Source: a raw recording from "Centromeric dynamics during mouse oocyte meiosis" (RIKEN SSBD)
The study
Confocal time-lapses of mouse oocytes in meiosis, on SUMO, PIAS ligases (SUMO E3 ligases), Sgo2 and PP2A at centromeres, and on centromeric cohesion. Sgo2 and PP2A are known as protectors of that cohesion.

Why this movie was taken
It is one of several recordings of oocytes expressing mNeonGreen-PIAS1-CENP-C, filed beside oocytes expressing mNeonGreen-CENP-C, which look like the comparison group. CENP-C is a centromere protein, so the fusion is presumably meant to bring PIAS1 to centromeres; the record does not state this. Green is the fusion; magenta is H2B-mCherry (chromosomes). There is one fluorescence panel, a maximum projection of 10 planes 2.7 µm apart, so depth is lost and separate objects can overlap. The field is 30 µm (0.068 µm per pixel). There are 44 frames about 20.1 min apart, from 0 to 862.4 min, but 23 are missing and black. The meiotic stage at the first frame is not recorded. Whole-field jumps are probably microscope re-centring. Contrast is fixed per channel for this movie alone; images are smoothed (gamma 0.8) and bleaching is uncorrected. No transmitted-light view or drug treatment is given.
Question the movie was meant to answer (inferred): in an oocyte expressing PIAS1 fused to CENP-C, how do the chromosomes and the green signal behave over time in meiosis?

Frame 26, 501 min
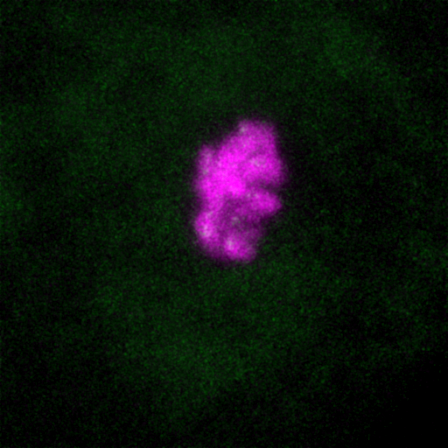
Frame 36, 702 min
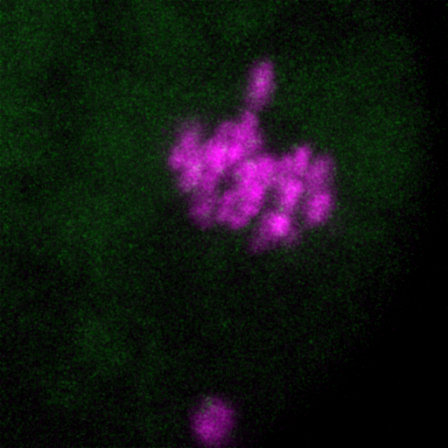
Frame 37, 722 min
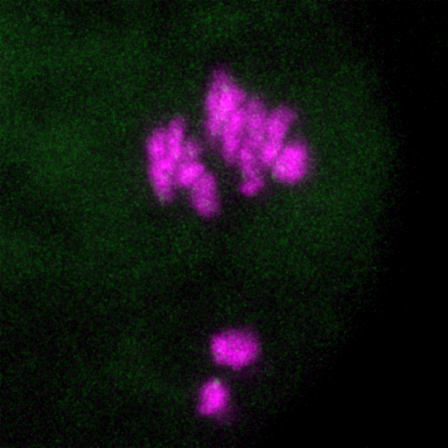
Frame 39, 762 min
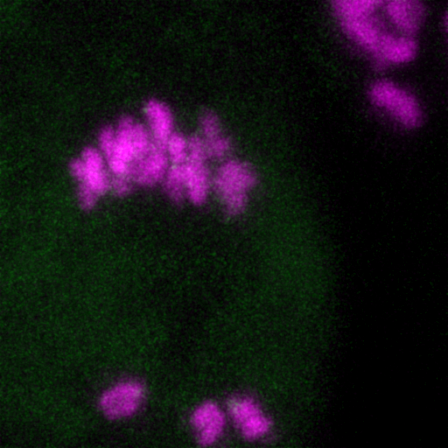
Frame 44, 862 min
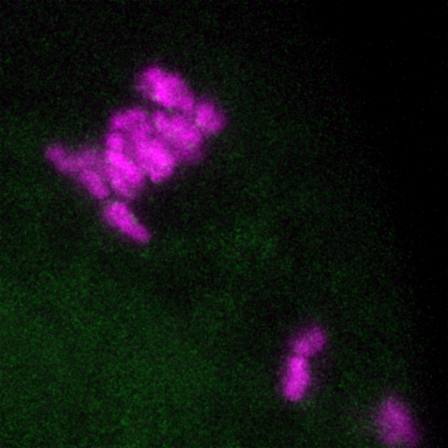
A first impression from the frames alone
A few chromosomes stay near one presumed meiosis II spindle pole and do not congress for at least 160 min. Seen: one body lies about 10 µm from the band at 702 min, two bodies at 722 min, three about 12 µm away at 762 min, one lobed and one slender at 802 min, and a joined pair plus an outermost body about 19 µm away at 862 min. They stay along the chromosomes' shared axis even after the band has turned. At 762 min they surround the end of a wedge that excludes the cytoplasmic fusion, and the polar-body set lies on the opposite side. Known: lost centromeric cohesion frees single chromatids that cannot bi-orient, and dyads with both sister kinetochores attached to one pole also sit near that pole. Inference: either explanation fits. The notes' H2B estimate (at least a twentieth of the egg's signal each) leans towards whole dyads, which would mean an attachment fault and not lost cohesion. This is the observation closest to the study's question.

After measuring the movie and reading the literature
Chromosomes stranded to one side in an egg
In one of four mouse eggs carrying a centromere-targeted SUMO ligase, a few chromosomes, probably still paired, lay well off to one side of the lined-up set in all five surviving frames of the last 160 minutes; neither the cause nor any link to the added protein could be tested.

What could not be tested comes first: no spindle label, no resolvable centromere count, and no control egg in meiosis II. Pole, attachment and any role of the fusion are therefore untested.

After its first meiotic division a mouse egg lines up about 20 two-chromatid chromosomes (dyads) and waits. In 1 of 4 PIAS1-CENP-C eggs a few chromosomes are not in the line. In all 5 surviving frames of the 9 between 702 and 862 min, bodies lie 9-20 µm clear of the band on one side, 63-89° from its long axis. Green haze around them is at egg level in four frames and ambiguous in the first. A group is always out; that it is the same chromosomes is inference, since bodies cannot be matched across 20-60 min steps.

They are more likely dyads than single chromatids. All 10 usable H2B readings (0.95-2.2 band units) exceed the 0.5 expected of a chromatid. The ruler is coarse: known dyad sets scatter from about 0.4 to 1.7, and four readings are above a usual dyad, so two overlapping dyads or an unseparated bivalent are possible. Of six fusion foci above noise, five face the band and one slightly away; five further readings are noise. The green-poor wedge is clear at 722 and 762 min only.

In normal mouse eggs chromosomes do visit the pole region, up to 15 µm out, in prometaphase II, and syntelic dyads sit there, but alignment is complete about 150 min after anaphase I. Here the strays are out 240-420 min after it. The position is ordinary; the lateness is not. Single chromatids are reported not to linger near the pole in prometaphase II, which speaks against lost cohesion.

The other eggs do not support a general effect. None of three other PIAS1-CENP-C eggs has such a group: L21 has one probable stray, L24 one body 2.9 µm out, L18 none. Both CENP-C oocytes opened show no division in their surviving frames. The contrast, 4 of 4 dividing against 0 of 2, may matter more than the strays, but the numbers are small. This egg also had off-band bivalents in meiosis I. Misaligned meiosis II chromosomes occur in controls: 14.5% in one study, about 20% in another.

Projection cannot invent isolated bodies, but it can merge them and shorten distances. The probable source, Ding et al. 2018, was not available to read. Verdict: real, ordinary in kind, cause undetermined; failed alignment of dyads is the best reading, at about 55%.

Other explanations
1. Chromosomes left behind at anaphase I and never captured by the meiosis II spindle (about 20%). For: objects 11-13 µm from the set in frame 24. Against: those may be the other daughter set; frames 25-27 show no stray, but the field is too narrow to exclude one.
2. One or two unseparated bivalents, with or without dyads (about 10%). For: ratios of 1.8-2.2 and off-band bivalents in meiosis I. Against: other bodies read 0.95-1.6.
3. Single chromatids from lost cohesion (about 6%). Against: no usable reading near 0.5; single chromatids are reported not to be delayed near the pole in prometaphase II. For: focus count unresolved; the ratio is biased upward by overlap in the band, and dyads themselves scatter down to 0.36.
4. Strays in a polar body above or below the egg (about 5%). Against: egg-level green in 4 of 5 frames. For: frame 36 is ambiguous, and a projection cannot fully exclude it.
5. A second small or multipolar spindle (about 4%); no tubulin.
Cause: fusion, overexpression, phototoxicity and ordinary in vitro error are all open.

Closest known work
Nearest: PMC6680117 (opened), 3D live tracking of mouse meiosis II. Same: chromosomes up to 15 µm out, syntelic dyads near poles. Differs: there they congress in about 70 min; here a group is out 240-420 min after anaphase I. What is left as new is one more egg, with a different construct and a late time; not a new kind of behaviour.
PMC11442388 (opened): loss of the inner Aurora B/C pool misaligns chromosomes at metaphase II; single chromatids are not held near the pole in prometaphase II. Differs: inhibitors and Sycp3-null eggs.
PMC8586017 (opened): CENP-V-null eggs, proper alignment in 33% of meiosis II cells against 80% of controls, with up to 5 misaligned. Same class, other cause.
PMC5342138 (opened): Spc24 knockdown, 49% misaligned against 14.5% of controls; strays occur in controls.
PMC12436617 (opened): separase control; summarises Ding 2018.
PMC8013787 (opened): deprotection of cohesin at meiosis II; no matching observation in the passages read.

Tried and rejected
Counting foci per stray to tell dyads from chromatids: 5 of 11 readings are at noise, so no count is given. H2B as an exact copy-number ruler: calibration shows a 10-90% spread of roughly 0.4-1.7 for dyad pieces, so it argues against chromatids but cannot prove dyads. The wedge as evidence of a spindle: present in 2 of 5 frames only. Following strays back to anaphase I: frames 28-35 are missing and the field is narrow. Splitting the joined pair at 862 min: the cut gave an implausible 0.24 fragment. Comparing with CENP-C eggs: the two opened do not divide; CENP-C L14 and L18 were not opened (limit of five).

Could the processing produce it? Projection cannot create isolated bodies, but it shortens true distances, can merge two bodies into one (possible for the 2.2 readings), and undercounts the band. The crop limits how many strays are seen. Saturation touches a few hundred pixels at most per frame, and would lower, not raise, H2B.

